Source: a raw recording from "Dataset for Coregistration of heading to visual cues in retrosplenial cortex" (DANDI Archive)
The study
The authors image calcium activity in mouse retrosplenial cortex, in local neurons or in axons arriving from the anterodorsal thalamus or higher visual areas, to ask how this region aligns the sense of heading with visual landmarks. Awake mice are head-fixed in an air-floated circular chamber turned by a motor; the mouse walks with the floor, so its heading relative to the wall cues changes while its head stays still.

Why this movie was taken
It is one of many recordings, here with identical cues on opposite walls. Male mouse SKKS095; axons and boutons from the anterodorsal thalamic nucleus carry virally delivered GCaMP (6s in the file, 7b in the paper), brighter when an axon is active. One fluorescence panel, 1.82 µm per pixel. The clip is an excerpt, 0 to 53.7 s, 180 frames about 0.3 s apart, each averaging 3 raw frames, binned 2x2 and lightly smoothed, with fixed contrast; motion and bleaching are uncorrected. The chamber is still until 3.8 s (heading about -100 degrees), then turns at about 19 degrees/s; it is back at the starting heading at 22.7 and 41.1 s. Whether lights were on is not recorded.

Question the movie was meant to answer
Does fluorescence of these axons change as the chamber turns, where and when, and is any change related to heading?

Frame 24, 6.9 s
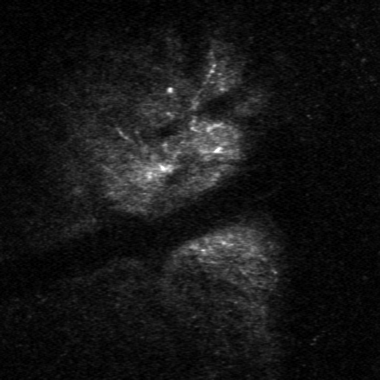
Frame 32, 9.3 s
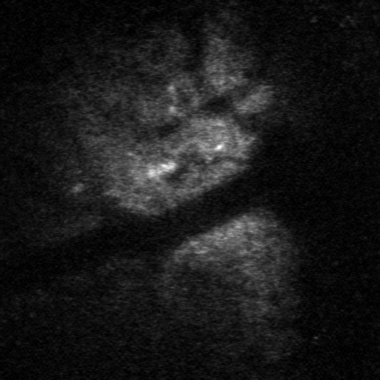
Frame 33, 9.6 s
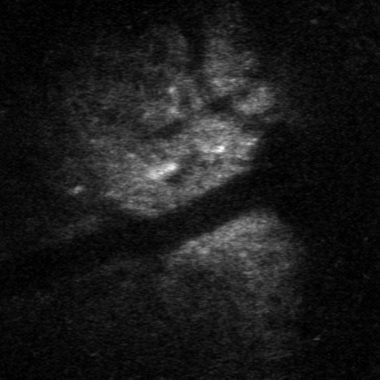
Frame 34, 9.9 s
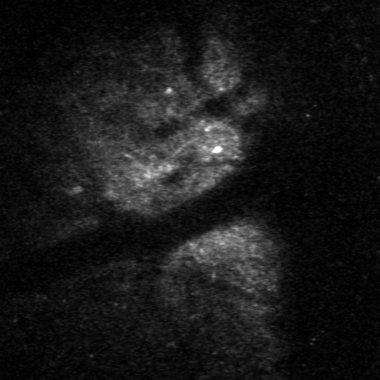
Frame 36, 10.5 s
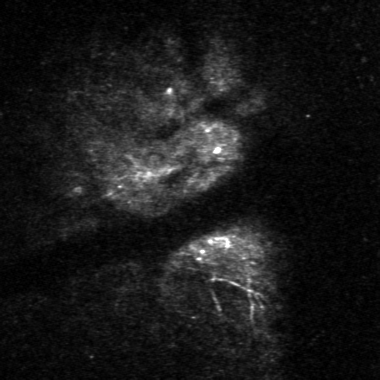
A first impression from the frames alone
The same axon set may fire in paired bouts about 5 s apart that recur about every 25 s, off the lap period. Seen: the set peaks near 1.2, 6.3, 26, 30.6 and 52.5 s, with a weaker rise near 3 s. First members of the pairs are about 25 and 26 s apart, and pair members about 5 s apart. One lap takes about 18.4 s. Inference: this could be an infraslow arousal or thalamic rhythm. It could also be an internal heading signal that turns more slowly than the chamber because the fixed head gives no vestibular input. The bout at rest argues against a pure rotation account. There are only two full pairs and the pattern was spotted after the fact, so chance is a real alternative.

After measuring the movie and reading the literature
Thalamic axon's repeated flashes, not a proven rhythm
One branching thalamic axon, or a few that fire together, lights up five times in 54 seconds and not at one fixed heading of the mouse, but five flashes in one short clip cannot show a 25-second rhythm or its cause.

What cannot be tested comes first: the clip ends before the predicted bout near 57 s, and lights, gait and pupil are unknown. No cause is shown.

The observation holds for one set of axon segments. It brightens in 5 bouts, at 1.2, 6.3, 26.1, 30.6 and 52.5 s, with the same spatial pattern in 5 of 5 (the template used three of them) and a decay of about 2 s. A small rise near 3 s makes the first pair a possible triplet. I earlier listed a weak 43.2 s peak as this axon. It is absent from the branch and bouton cluster, so it is probably a neighbour.

The rhythm is not established. The set's autocorrelation is 0.68 at 26.1 s, but random bouts do as well in 21% of runs. The narrower pair layout occurs by chance in 3.6%, with tolerances chosen afterwards. Activity maps between bouts are anticorrelated across the two cycles (-0.28, control 0.98), which disfavours a population-wide cycle. Against my reading, 26.1 s is the most prominent population lag in this clip. It includes the set; without it the bump is faint. A clear peak at 25.5 s appears in 0 of 5 other movies, but this axon cannot be followed there.

Nor is the set locked to one heading. Its 4 bouts during rotation rise at -60, -44, +44 and +111 degrees; a fifth comes at rest. It answered 2 of 3 passes near -50 degrees, and its lap 1-lap 2 tuning correlation is 0.34, so partial tuning remains possible. A two-fold preference (p 0.024, uncorrected) rests on those 4 bouts.

I earlier suggested that heading was unanchored in this clip. The new test weakens that. A lap peak stands out in 2 of 5 other movies and not here, but 3 of 5 lack a clear one too, and counts of lap-recurring ROIs do not differ (1 of 27 against 0 of 31 to 7 of 55; p 0.26-1.00).

Averaging three frames, smoothing and the fixed display cannot plausibly make selective branch flashes seconds apart. The short excerpt can make an apparent 25 s period from few events. A single plane may also hide a parent axon, so one axon or several cannot be separated. Residual motion is small, though a 0.8 px jump coincides with one bout.

Head-direction drift is known: ADN cells in head-fixed rats shift later each turn, thalamic populations drift in the dark, and the source paper states drift. What is left as new is five bouts of one set. Sparse or loosely anchored heading firing is the leading, unproven account.

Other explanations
(a) Chance grouping of five sparse bouts, about 30%: random bouts with a 3 s minimum gap give as high an autocorrelation peak in 21% of runs. Against: the narrower pair-pair-single layout occurs in 3.6%, with tolerances set after seeing the data. (b) Regular internal heading slower than the chamber (25 s rather than 18.4 s), about 10%. For: this clip's most prominent population lag is 26.1 s (25.5 s matched by 7% of lags), and some other ROIs have best lags of 25.5-26.4 s with r up to 0.64, though from few bouts and a free lag search. Against: that measure includes the set; without it the bump is faint (-0.16 at 26.4 s, -0.24 at 22.8 s, -0.17 at 28.2 s); activity maps between bouts are anticorrelated across the two cycles (-0.28; within-epoch control 0.98); two bouts 5 s apart would need a pause or reversal. (c) Partial heading or two-fold cue tuning, about 8%: two-fold vector length 0.50, p 0.024 uncorrected for two tests; one-fold 0.36, p 0.56; 4 bouts, one further bout at rest. (d) Infraslow arousal, about 5%: global brightness jumps near 9.6 and 23.7 s, not at bouts; no pupil or gait data. (e) Motion or focus, about 2%: fixed branch pattern and calcium-like decay argue against.

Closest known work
Nearest opened: PMC9770022 (passages): ADN head-direction cells in rats under long rotation; in head-fixed rats preferred directions shifted later with each turn, in dark and light alike, underestimating speed by about 3.5-5 degrees/s, and cells kept firing when no longer directional. Same: ADN firing that moves relative to actual heading. Differs: the whole animal was rotated with vestibular input, faster, with electrophysiology; the shift was cumulative, whereas this set's is irregular. PMC10060160 (opened, passages): thalamic HD population imaging, drift in darkness. PMC10932540 (opened, passages): ADN and retrosplenial HD drift together in darkness; no paired bouts in passages read. PMC6198276 (abstract only): infraslow review. Left as new: only one axon set's five-bout timing in a fixed-head rotating chamber, cause untested.

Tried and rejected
Pair-pair-single detector over distinct ROIs: 0 hits in all six movies, but it also missed the known set (0 of 27 in the main movie), so it failed its own positive control and is not used. My earlier statement that no other ROI shows the pattern is therefore narrowed: among 27 distinct ROIs no other trace correlates above 0.42 with the set, after merging at r>0.5. Heading lock was tested by vector length, lap lag by prominence and Fisher test. Lap-lag ranks are over neighbouring lags, which are not independent, so they are descriptive. Soma movie rec_16005597 drifts strongly and is a poor control. Dark-corner brightness rises slowly from about 9.7 to 10.6, no usable light step. NMF splits axons across parts; some ROI traces have inverted dips from background subtraction. Bout-map correlations are 0.58-0.81 except 0.22 for bouts 3 and 4, whole-field maps that include other axons active then. No ring decoder attempted.

